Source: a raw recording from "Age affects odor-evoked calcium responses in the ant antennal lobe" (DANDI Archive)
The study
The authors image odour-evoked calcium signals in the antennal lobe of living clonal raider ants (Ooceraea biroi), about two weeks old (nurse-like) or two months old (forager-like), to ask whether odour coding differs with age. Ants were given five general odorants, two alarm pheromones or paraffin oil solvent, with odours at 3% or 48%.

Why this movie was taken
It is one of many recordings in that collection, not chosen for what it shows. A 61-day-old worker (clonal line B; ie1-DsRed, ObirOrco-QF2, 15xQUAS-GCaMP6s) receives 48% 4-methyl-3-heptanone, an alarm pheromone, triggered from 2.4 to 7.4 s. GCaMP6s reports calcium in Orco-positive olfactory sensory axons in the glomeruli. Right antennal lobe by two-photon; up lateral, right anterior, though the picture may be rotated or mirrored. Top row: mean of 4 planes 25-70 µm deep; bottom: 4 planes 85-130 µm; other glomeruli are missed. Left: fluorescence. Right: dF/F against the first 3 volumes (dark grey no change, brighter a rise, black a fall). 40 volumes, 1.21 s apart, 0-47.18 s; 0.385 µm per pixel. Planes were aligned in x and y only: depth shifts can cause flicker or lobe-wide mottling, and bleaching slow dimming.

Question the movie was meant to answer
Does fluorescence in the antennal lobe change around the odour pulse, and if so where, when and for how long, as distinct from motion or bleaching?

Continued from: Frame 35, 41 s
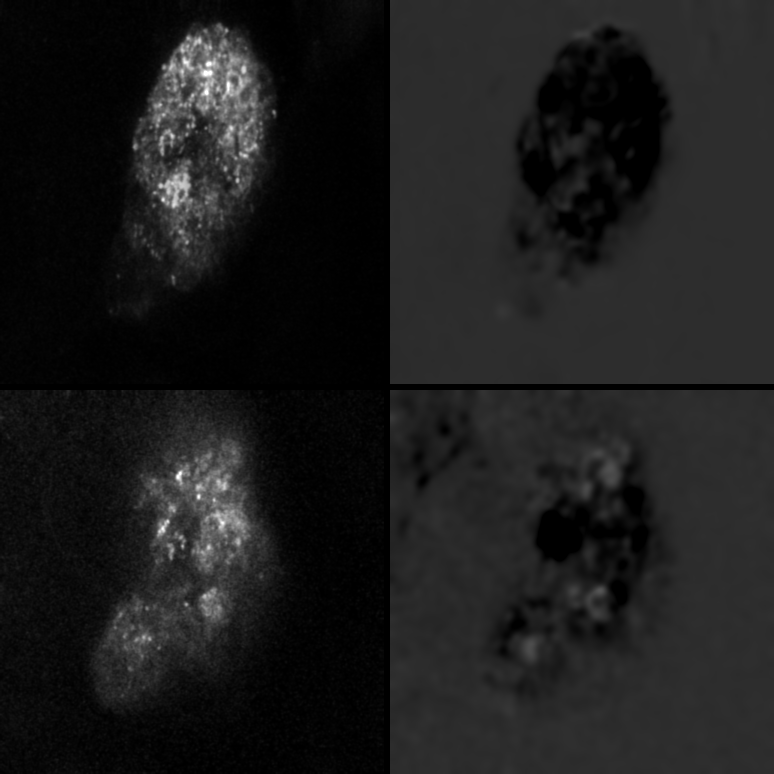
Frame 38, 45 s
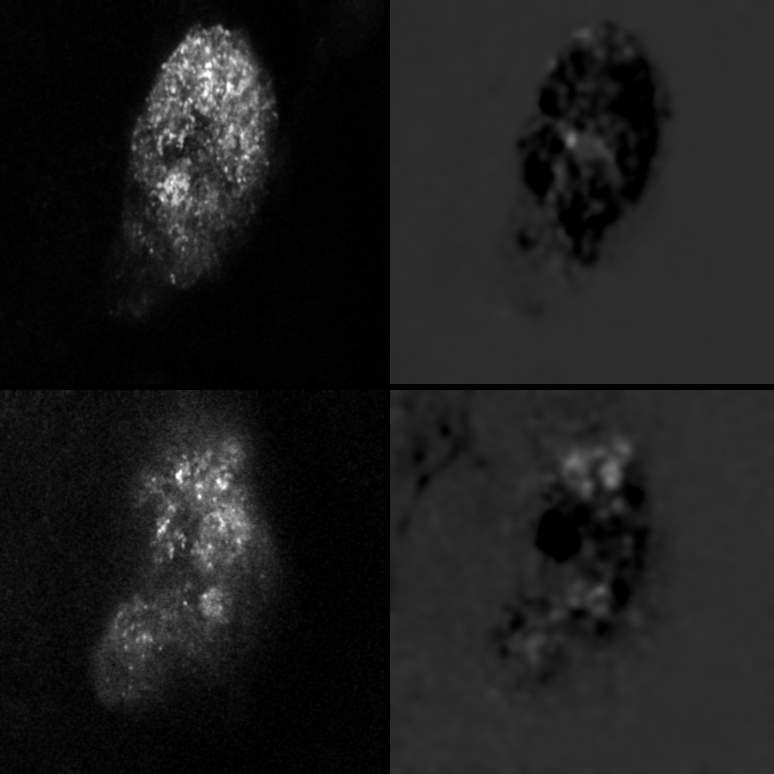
The lobe is still settling in depth after its jump, and its sensory axons show no activity pattern that stands apart from that movement. The deep lateral axons rise at 42 s, peak at about 30% at 44 s and slip back by 45 s, with a different set of granules from rest in view at the peak. Meanwhile, the small glomerulus stays at or slightly below baseline on average, with a faint rim around a darker centre at 44 to 45 s, and the medial compartment's patch breaks up. This is the earlier see-saw again, so a tilt or depth shift is likelier than late firing almost 40 s after the pulse.

The shallow lobe lightens towards its medial end at 44 s, then darkens again by 45 s. Bleaching cannot reverse like that, so movement must cause at least this part of the darkness. The very bright spots remain at about half their starting brightness, through displacement, bleaching or both. The glomerulus shows no second rise when the lobe moves this much, which supports reading its rise and fall from 5 to about 25 s as a calcium response to the alarm pheromone.

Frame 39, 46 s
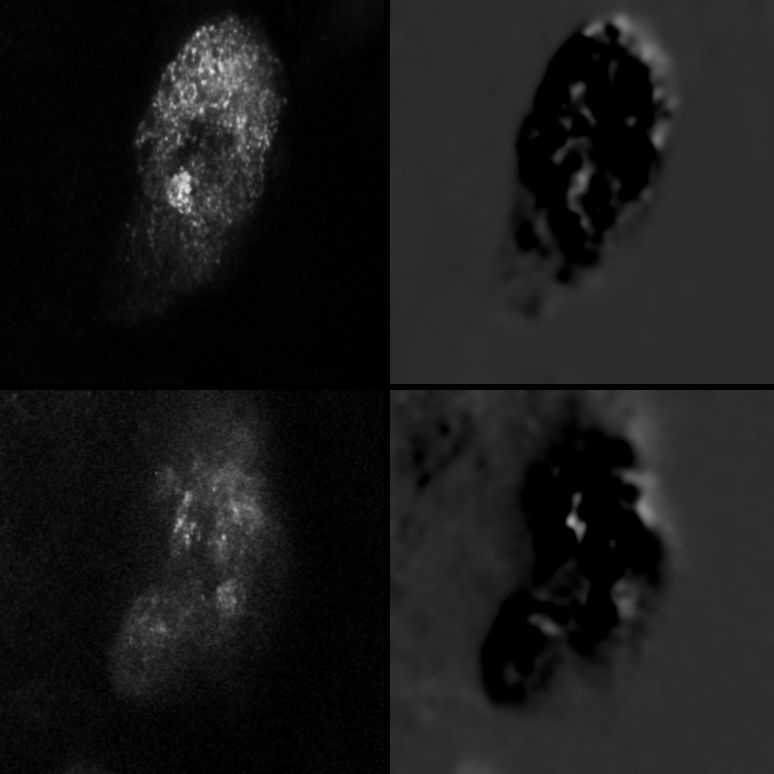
The antennal lobe has jumped again within one volume (1.2 s), about 6 s after the first jump, so the ant is probably making repeated body movements or pressure pulses. The deep structures move together: the small glomerulus shifts anteriorly and slightly laterally by roughly half its width, along with the very bright spots and the medial compartment. The deep lateral axons lose their crisp granules, and the shallow lobe's dark central gap widens while its axon cluster becomes more compact but hardly shifts. That unequal displacement between depths suggests a tilt or depth change as well as a sideways slide.

dF/F goes black across most of both levels and brightens along the anterior edge, the same pattern as at 40 s. The bright strip within the deep lobe is the row of very bright spots in its new position, not newly active sensory terminals. This near-repeat of the first jump, almost 40 s after the trigger ended, supports displacement over inhibition or a late alarm pheromone response.

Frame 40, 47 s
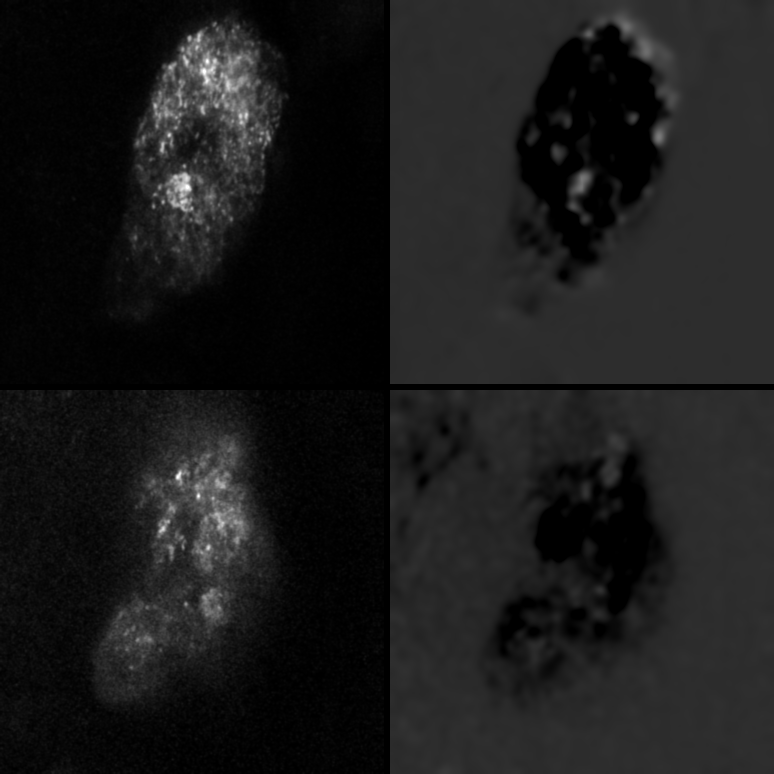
The deep antennal lobe is recoiling from its second jump, and its sensory axons again look displaced rather than inhibited. The small glomerulus, the very bright spots and the medial compartment slide posteriorly together within one volume (1.2 s), and crisp granules return among the lateral axons as much of the deep darkness lifts. The shallow lobe stays almost wholly dark with a bright anterior margin, so recovery is uneven, probably from a remaining tilt or depth shift, or because the two depths were scanned at different moments of the recoil.

The small glomerulus is visible but now about 17% below baseline, much like the deep lobe around it, without the rim it had after the first recoil. This shared dimming reflects misplaced tissue and probably some bleaching, so it says nothing about calcium below rest.

The recording ends with one probable response: this glomerulus's compact rise from 5 to 12 s and its slow fall to near baseline by 25 to 30 s, distinct from the lobe-wide movement that dominates later. Other brightenings here follow displacement.

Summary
In the antennal lobe, Orco-positive sensory axons deliver odour signals to glomeruli. Odour opens receptor–Orco channels, the neurons spike, and calcium entering their terminals drives transmitter release and brightens GCaMP6s.

Here 4-methyl-3-heptanone was triggered from 2.4 to 7.4 s. Lateral axons in the deep planes brightened at 4 s but fell back by 6 s while the odour was still on, and their granule pattern changed too, suggesting a depth shift. A small glomerulus about 11 µm across, anterior to the rounded medial compartment, began to brighten at 5 s, paused near 20% at 6 to 7 s, peaked at about 50% at 12 s, and then declined to about 30% at 18 s, 18% at 24 s and under 10% at 28 to 30 s. Small swings of about a tenth, opposite to the lateral axons, rode on this decline.

Meanwhile the lobe shifted repeatedly in depth. It jumped at 40 s, sprang back at 41 s, jumped again at 46 s and partly recoiled by 47 s. The widespread late darkness followed displacement, probably with some bleaching, rather than inhibition.

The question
Yes, probably in one place. The small deep glomerulus rises from 5 s, within the pulse, peaks about 5 s after it ends and is nearly back at baseline by 25 to 30 s. Several things favour calcium over movement: no other part of these planes rises comparably; at 8 to 12 s and at 17 s the lateral axons and shallow lobe keep their resting texture while the glomerulus is raised by about 40 to 50%; and the movement-linked swings are several times smaller than the peak. In a second recording of this ant with the same odour, the corresponding place rises and falls again, although that recording is disturbed by an early jump; with isopropanol it does not stand out from its surroundings. Two other old ants each show one strongly responding compact glomerulus with a similarly slow onset. The exact duration is less certain because depth shifts, a late rim-like signal and bleaching distort the tail. The lateral flicker and the jumps at 40 and 46 s are mainly movement; the slow shallow dimming mixes drift and perhaps bleaching. No lobe-wide odour response is evident, but missed glomeruli could have responded.

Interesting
1. The small glomerulus kept rising after the trigger and outlasted it by some 20 s; in two other ants the response was still clear at 35 s. Its sensory neurons might keep firing, or odour might linger on the antenna. Confidence in the slow time course is moderate, in its cause low. Solvent trials, odour measurement at the antenna, antennal recordings and three-dimensional registration to a calcium-insensitive marker would separate these explanations.

2. The brain jumped twice, about 6 s apart, by about 7 µm in the deep planes, anteriorly and slightly laterally. A similar jump occurs near the start of this ant's other alarm pheromone recording, around 2 to 4 s. The displacement is clear, but its cause is unknown: muscle contraction, haemolymph pumping or struggling are possible. 4-methyl-3-heptanone does unsettle and repel freely moving workers (PMC9941220), but a link to these jumps is a guess. Filming the antennae, mandibles and legs during alarm pheromone, solvent and no-odour trials would test it.

3. The deep lobe contains intensely bright spots already present before odour, which lose about half their brightness during the recording, partly through depth movement. They could be large axon varicosities with abundant GCaMP6s, or autofluorescent deposits in an old ant. I am confident they exist but not what they are. Emission spectra, GCaMP-negative siblings and anti-GFP with synaptic staining, compared between ages, would distinguish these.

